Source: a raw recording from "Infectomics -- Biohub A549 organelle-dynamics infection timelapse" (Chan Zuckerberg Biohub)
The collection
Live A549 human lung adenocarcinoma cells carrying fluorescent reporters were filmed on Mantis, a combined label-free and light-sheet microscope, to follow organelles over time with and without virus. With this marker there are 45 dengue fields (MOI 5, five wells) and 9 uninfected control fields (one well). Fields of one well can overlap, so they are not independent replicates.

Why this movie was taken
It is one dengue field among many, not chosen for what it shows, and may be uneventful. Left panel: fluorescence, green = TOMM20 (mitochondria), magenta = pAL40 (viral infection reporter). The record does not explain how pAL40 works; from general knowledge, flavivirus sensors of this kind are anchored in the endoplasmic reticulum and move into the nucleus once the viral protease cuts them. Right panel: label-free phase of the same field, one plane. There are 67 frames, 30 min apart, from 4 to 37 h after infection (taking the archive's 'hours post perturbation' as the first frame); 0.227 µm per pixel. Fluorescence is a projection that may miss part of the cells' depth, shown with gamma 0.7 and fixed contrast; the brightest parts can saturate. Bleaching, drift and focus are uncorrected. Machine-predicted channels are not shown.

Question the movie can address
Do the infection reporter, the mitochondria and cell shape change over these hours, when, and in which cells?

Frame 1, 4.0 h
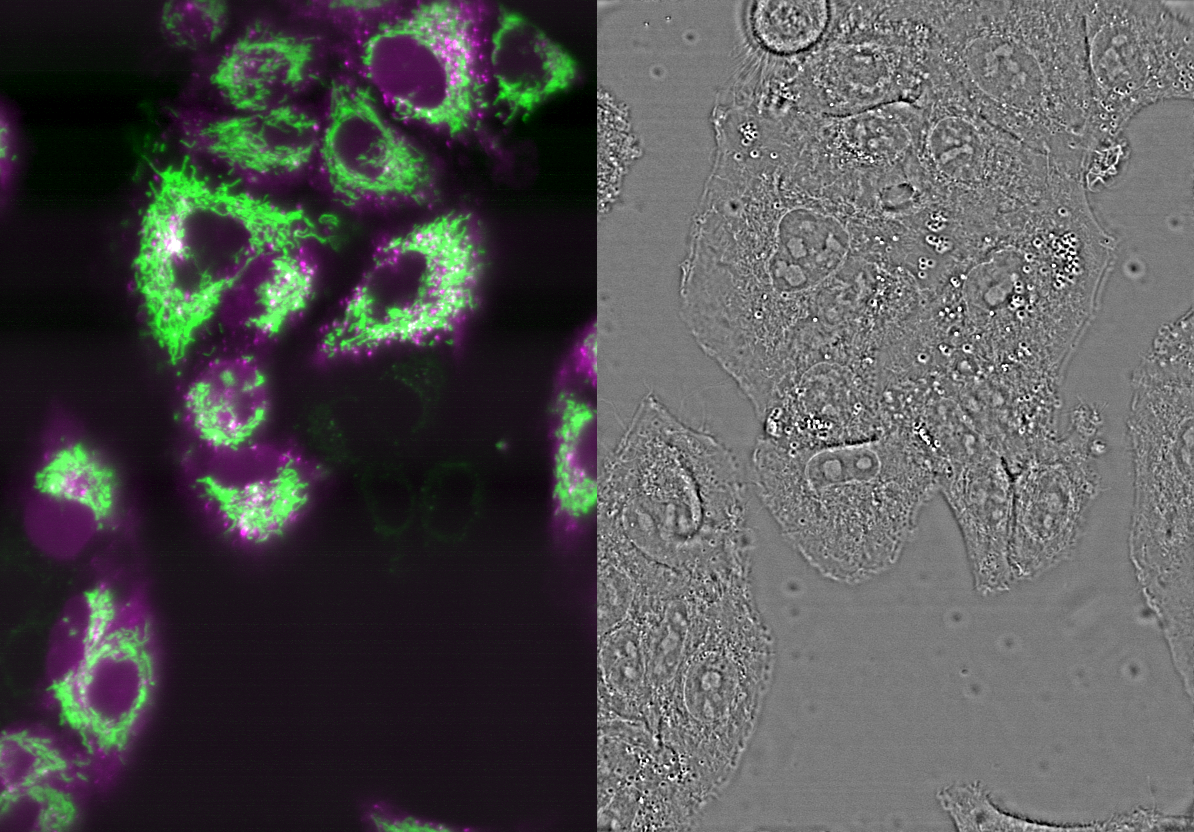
These A549 cells form an epithelial colony whose mitochondria are outlined by TOMM20, a receptor subunit of the outer-membrane complex that imports nuclear-encoded proteins. Dengue virus enters by endocytosis, translates its genome at the endoplasmic reticulum and builds replication sites there. If pAL40 works like other flavivirus sensors, the viral NS2B-NS3 protease would cut it from the ER and let it enter the nucleus, so the movie can test whether that shift precedes changes in mitochondria or cell shape.

At 4 h most cells look healthy: they lie flat and joined, with intact nuclear outlines and clear nucleoli, and their mitochondria form dense networks of threads around the nucleus. One small cell in the colony has clumpier mitochondria, and a cell at the colony's upper edge is rounded with retraction fibres, which fits mitosis or early detachment equally well.

The reporter is not uniform. Many cells carry it as perinuclear puncta, perhaps in lysosomes or aggregates, with dark nuclei, while a few already show diffuse nuclear signal. Because 4 h is early for much viral protease, that signal is probably partly baseline leakage, so each cell must be judged against its own start. Several cells at the colony's lower edge barely express either marker, so they can be followed only by phase.

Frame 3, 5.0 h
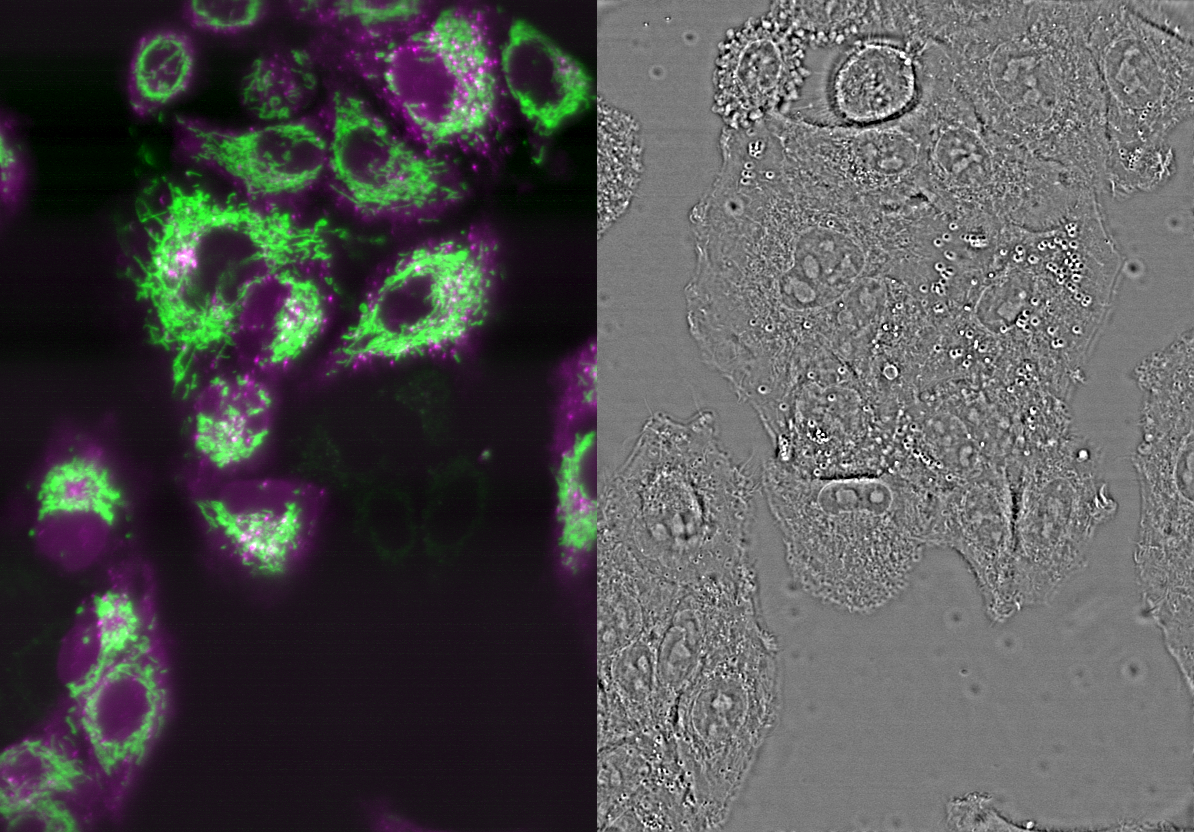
The colony is still proliferating, with no sign yet of a viral effect. The rounded cell at its upper edge was probably in mitosis, rather than detaching: by 4.5 h two compact cells lie there, each with a ring of TOMM20-labelled mitochondria, and the fully visible one shows a smooth nuclear outline. Its knobbly surface fits the blebbing of daughter cells as they respread, although the second cell is cut by the field edge and early apoptosis of the first is not excluded.

A neighbour that was flat at 4.5 h has rounded by 5 h, and its mitochondria have broken from a perinuclear network into scattered pieces. This probably marks mitotic entry, when the cortex stiffens and mitochondria fragment for partitioning. Nuclear envelope breakdown would let pAL40 mix through the cell, so its diffuse signal there cannot be read as cleavage.

Elsewhere the reporter pattern holds and mitochondria only rearrange. The lower-edge cell ruffled briefly and edged forward.

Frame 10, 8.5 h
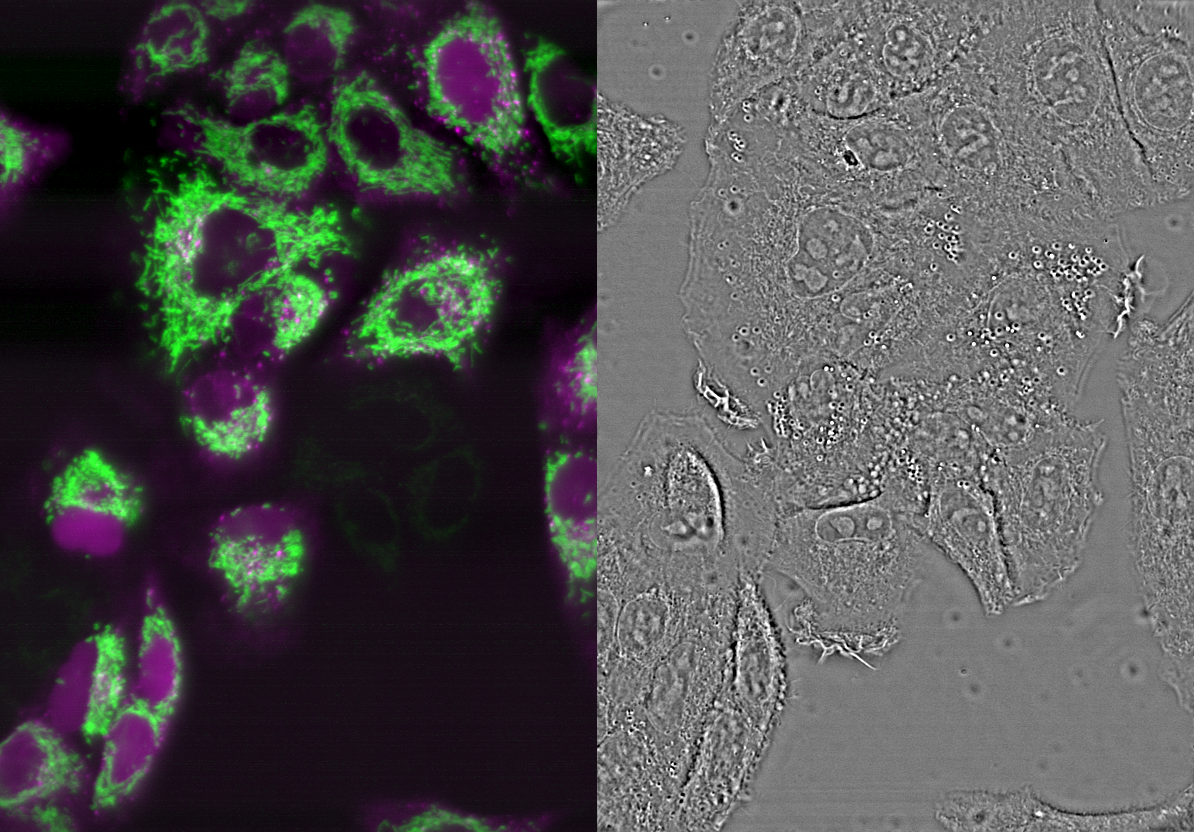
Two divisions run to completion, while the reporter begins to build up in the nuclei of some cells. The rounded cell at the colony's upper edge splits into two blebbing cells by 5.5-6 h. These spread into flat cells with clear nucleoli, confirming mitosis, and their knobbly neighbour also flattens, which weakens the apoptosis alternative. In the lower-left group, a flat cell rounds at 6 h and is already two narrow daughters joined by a thin bridge at 6.5 h, each inheriting a share of the mitochondria.

pAL40 grows stronger in both daughter nuclei through 8.5 h, but reporter released or mixed during mitosis could contribute. More telling is the cell to the left of the gap: it does not divide, yet its nuclear signal, nearly level until 6 h, roughly doubles by 8.5 h. The large upper-right cell, bright at the start, gains less clearly. Viral protease cleavage is plausible, because a comparable sensor began moving into nuclei at about 8 h in dengue-infected cells [PMC9640912], although both cells began with some nuclear signal and this one is also thickening. The large central cells keep dark nuclei. Their mitochondria stay threadlike and only rearrange, so no organelle damage accompanies the reporter shift yet.

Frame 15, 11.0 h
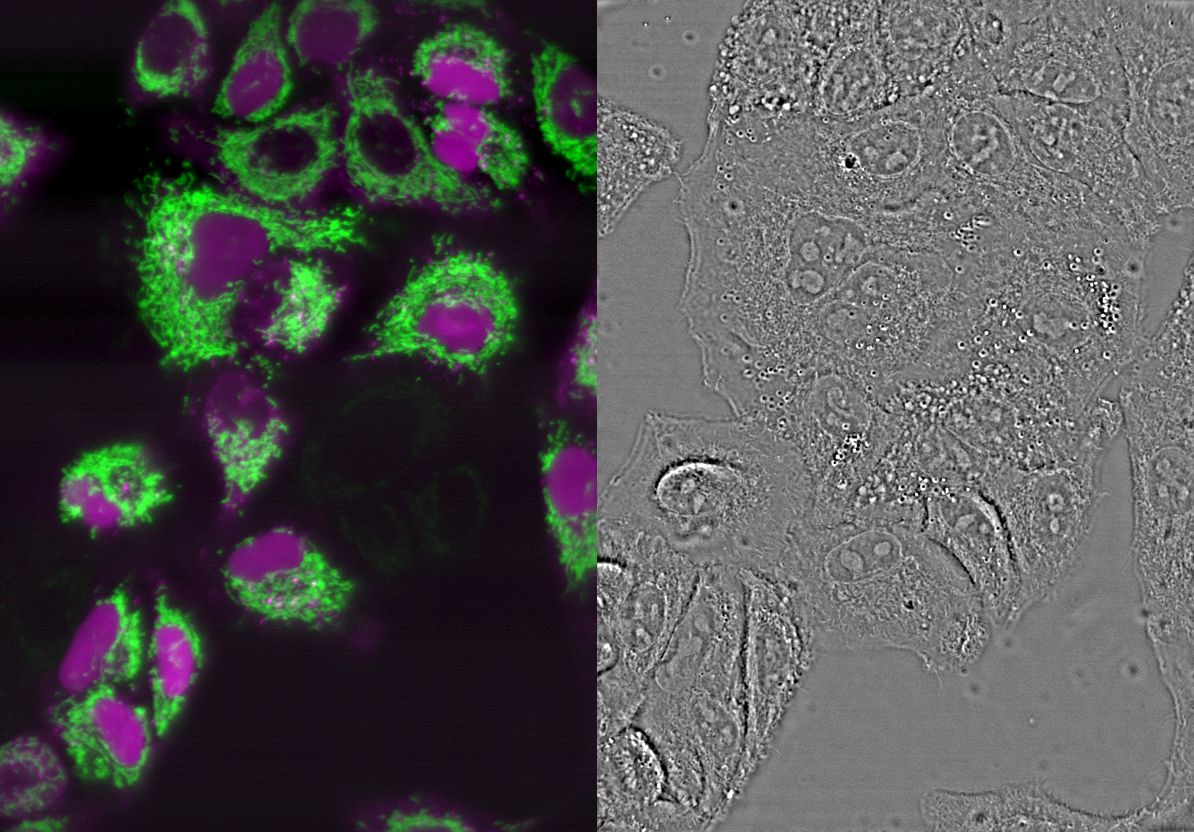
The reporter now enters nuclei that were dark, which is the clearest hint so far of viral protease activity. The large central cell and the neighbour across from it start together, at about 8.5-9 h, and by 11 h their nuclear pAL40 has risen about threefold and fourfold, without rounding or loss of the nuclear outline, so mitotic mixing cannot explain it. The colony-edge cell below and one upper-left daughter of the 5.5 h division, from 10 h, also brighten. The timing matches a comparable sensor, which entered nuclei from about 8 h of dengue infection and stayed out in uninfected cells [PMC9640912]; uninfected fields filmed here also keep dark nuclei. Two adjacent cells above the central one stay dark, arguing against a uniform drift in signal.

The large upper-right cell divides. Its nuclear pAL40 disperses at 9.5 h as the nuclear outline disappears, two blebbing cells stand there at 10 h, and by 10.5 h both respreading daughters have bright nuclei. The mobile reporter therefore returns quickly to re-formed nuclei, probably by import; one of these nuclei is cleft into two lobes by 11 h. The bottom-left cell probably enters mitosis at 11 h, losing its nuclear signal as it rounds.

In the newly positive cells mitochondria remain threadlike and well spread, so reporter entry precedes any obvious mitochondrial damage.

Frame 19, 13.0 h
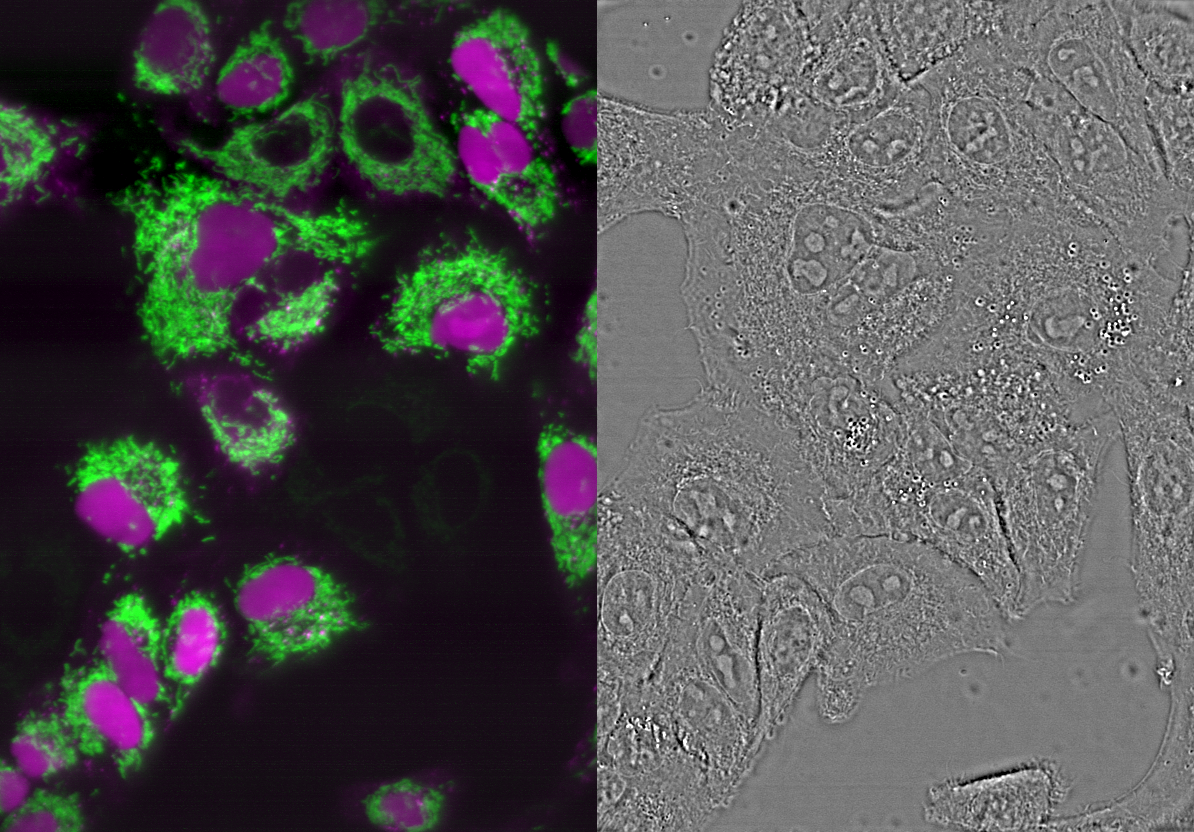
Nuclear pAL40 keeps building up cell by cell, while the colony goes on dividing and spreading. The nucleus of the right-hand neighbour brightens further, and a cell at the upper left gradually fills its dim nucleus without visibly rounding, which fits continued protease cleavage. The large central cell stays positive, but its small companion and the two cells above keep largely dark nuclei, so response still differs between touching cells; unequal infection or reporter expression could explain this.

The upper-right edge cell probably divides: it rounds and blebs at 12.5 h as its nuclear signal is lost, and two reporter-positive nuclei lie there at 13 h. The bottom-left cell regains nuclear pAL40 from 11.5 h and a second nucleus appears beside it, which also fits mitosis, though the field edge hides part. A lower-edge cell rounds, then partly respreads, so division or retraction remains possible.

Positive cells retain extended mitochondrial networks, with no clear organelle damage. The left-hand cell joins the main colony.

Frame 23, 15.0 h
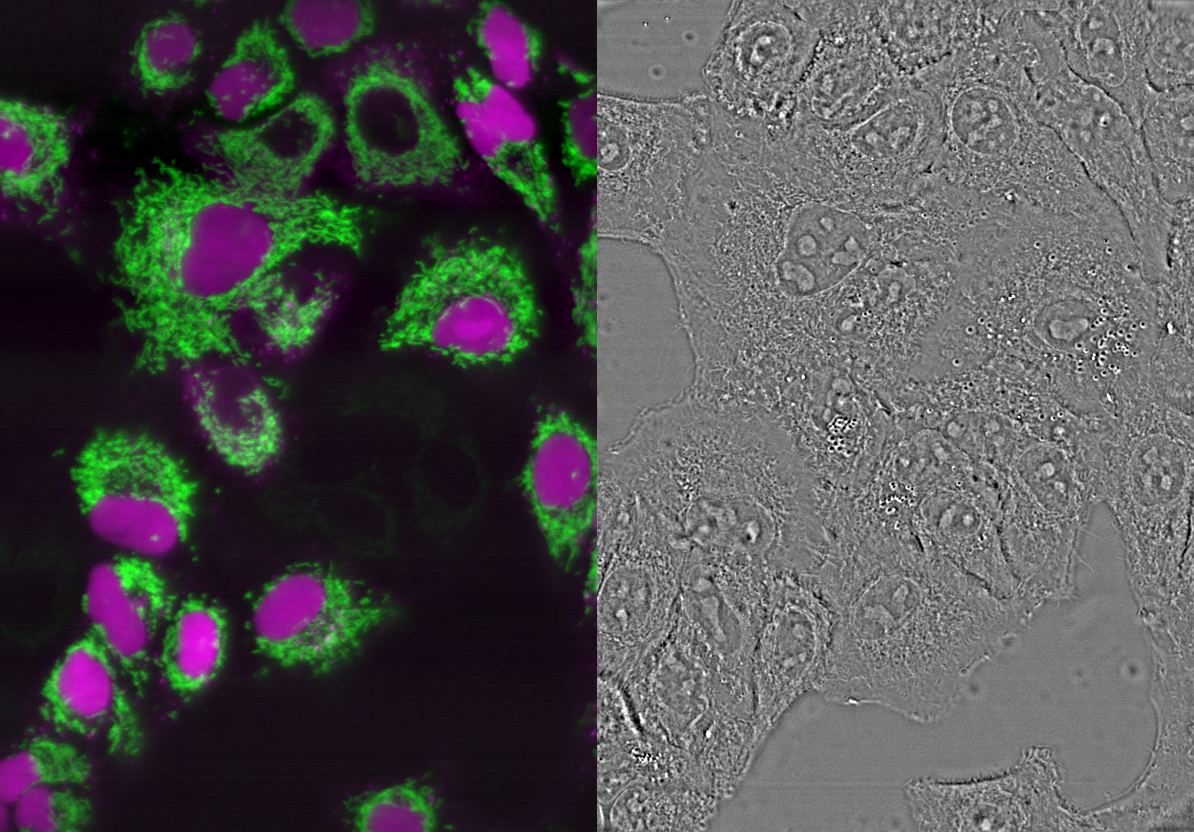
Reporter entry levels off in the early responders while slower cells are still filling, so infection or cleavage runs on different clocks in neighbouring cells. The large central cell and its right-hand neighbour, already positive, gain little more and peak at about 14-14.5 h, close to the time when a comparable sensor reached half its maximum in dengue-infected cells [PMC9640912]. The late risers are at the margins: the nucleus of the left-edge cell doubles its pAL40 between 13 and 15 h, although it is partly cut by the field edge, and a far upper-left nucleus gains about half without dividing.

The central cell's small companion, the cell beneath it and the two cells above still exclude pAL40. That these neighbours have not followed suggests little protease activity there, or too little reporter to reveal it. The lower-edge cell that rounded earlier regained its nuclear signal at 13 h and then holds it nearly steady while it flattens, as expected of recovery from rounding; no second daughter is visible, so division remains unproven.

The upper-left cell draws its mitochondria into a tighter ring but keeps its envelope, so it is contracting or perhaps approaching mitosis. Elsewhere positive and dark cells alike retain threadlike mitochondria, and the colony's lower margin advances, filling part of the cleft: no cytopathic effect yet.

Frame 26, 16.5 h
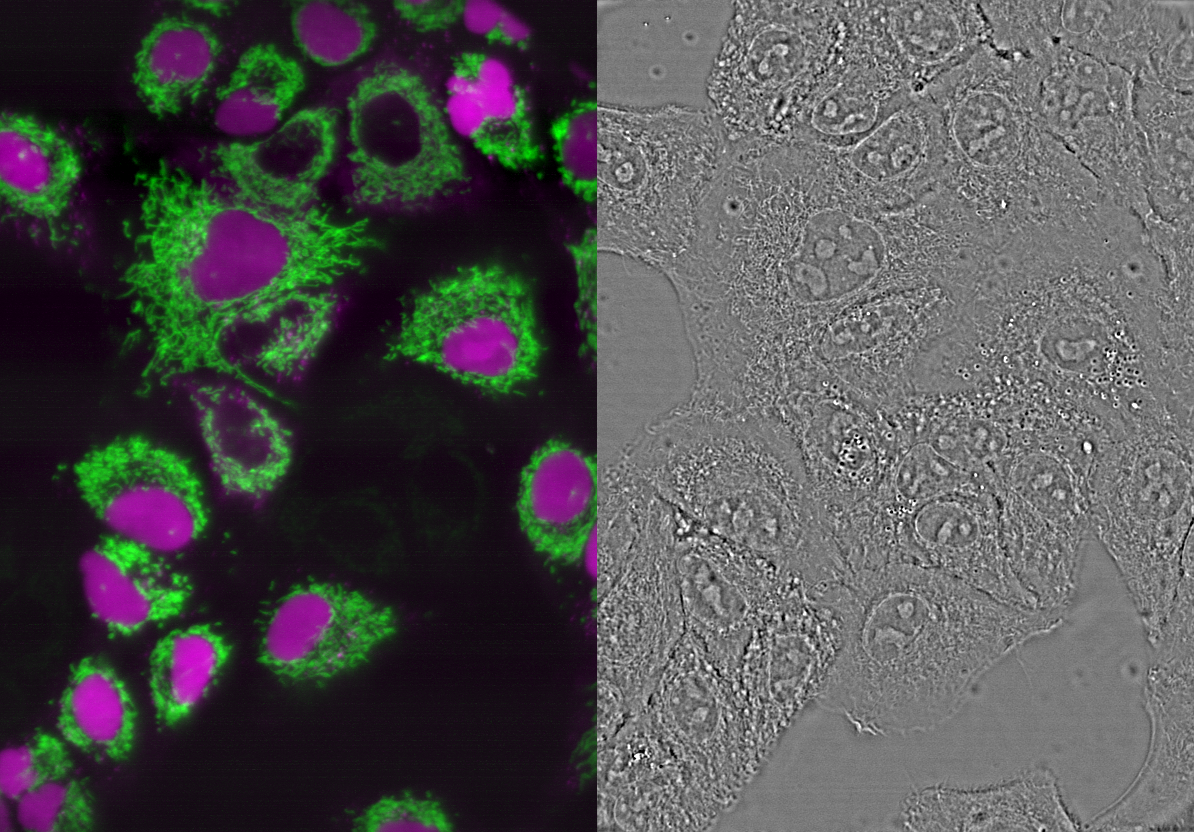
The early responders hold their reporter plateau while slower cells keep filling, and many cells reposition their mitochondria. The central cell keeps its nuclear pAL40 and sends long mitochondrial threads outward, some along the border with its small companion, so its network is neither fragmenting nor collapsing. The left-edge cell still gains about a third more nuclear reporter, and the far upper-left cell rises too. The companion and the cell beneath it shift mitochondria off their nuclei, revealing interiors dimmer than their reporter-bearing cytoplasm. This supports a real lack of nuclear entry there rather than absent expression.

The upper-left cell's mitochondria open out around an intact, positive nucleus, which weakens the idea that it was approaching mitosis.

Cells of the lower-left group shorten: their mitochondrial tails draw in toward bright nuclei, and their surfaces become more granular in phase by 16-16.5 h. The upper-right cell also compacts its mitochondria beside a bright, irregular nucleus. Contraction, crowding or early infection stress could explain both, with focus perhaps adding to the texture. None of these cells visibly detaches, so cytopathic damage is not established.

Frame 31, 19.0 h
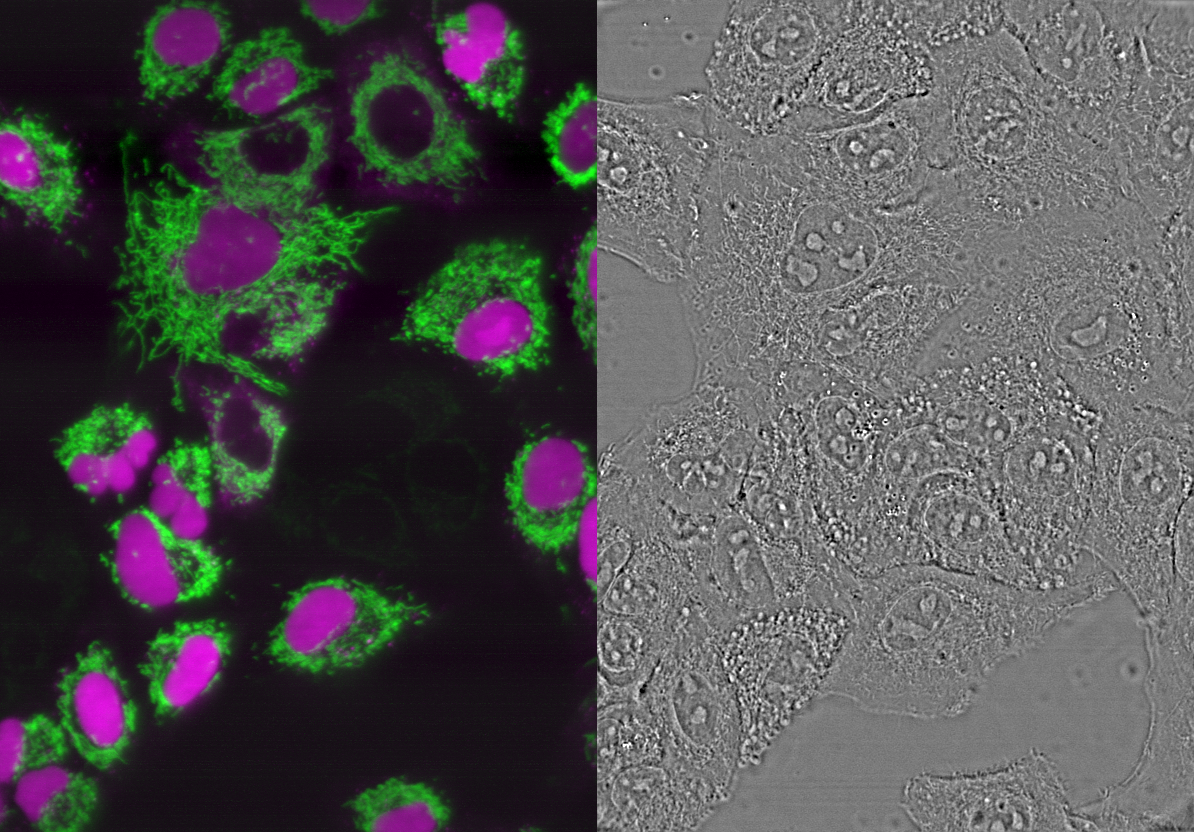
A reporter-positive cell in the lower-left group completes mitosis, so whatever frees its pAL40 has not blocked cell-cycle progression. By 17 h it has rounded on retraction fibres, its nuclear reporter has spread through the cell and its mitochondria have scattered. Two daughters stand there at 17.5 h, and by 18 h their nuclei are bright again, which fits re-import of already mobile reporter rather than new cleavage. Its shortening at 16-16.5 h may therefore have been preparation for division rather than infection stress.

Both daughter nuclei are already lobed when they refill at 18 h, and more deeply by 19 h. The defect thus dates from nuclear re-formation, which favours uneven chromosome segregation or faulty envelope reassembly, as is common in cancer lines; early apoptotic fragmentation is less likely because both cells have flattened and keep mitochondria. A nearly unlabelled left-edge neighbour also rounds at 17 h and respreads, probably dividing.

The left-edge positive cell keeps filling and levels off only at about 18-18.5 h. Elsewhere the dark nuclei stay dark, and the central cell retains its long mitochondrial threads. Several cells look more granular in phase, but none detaches.

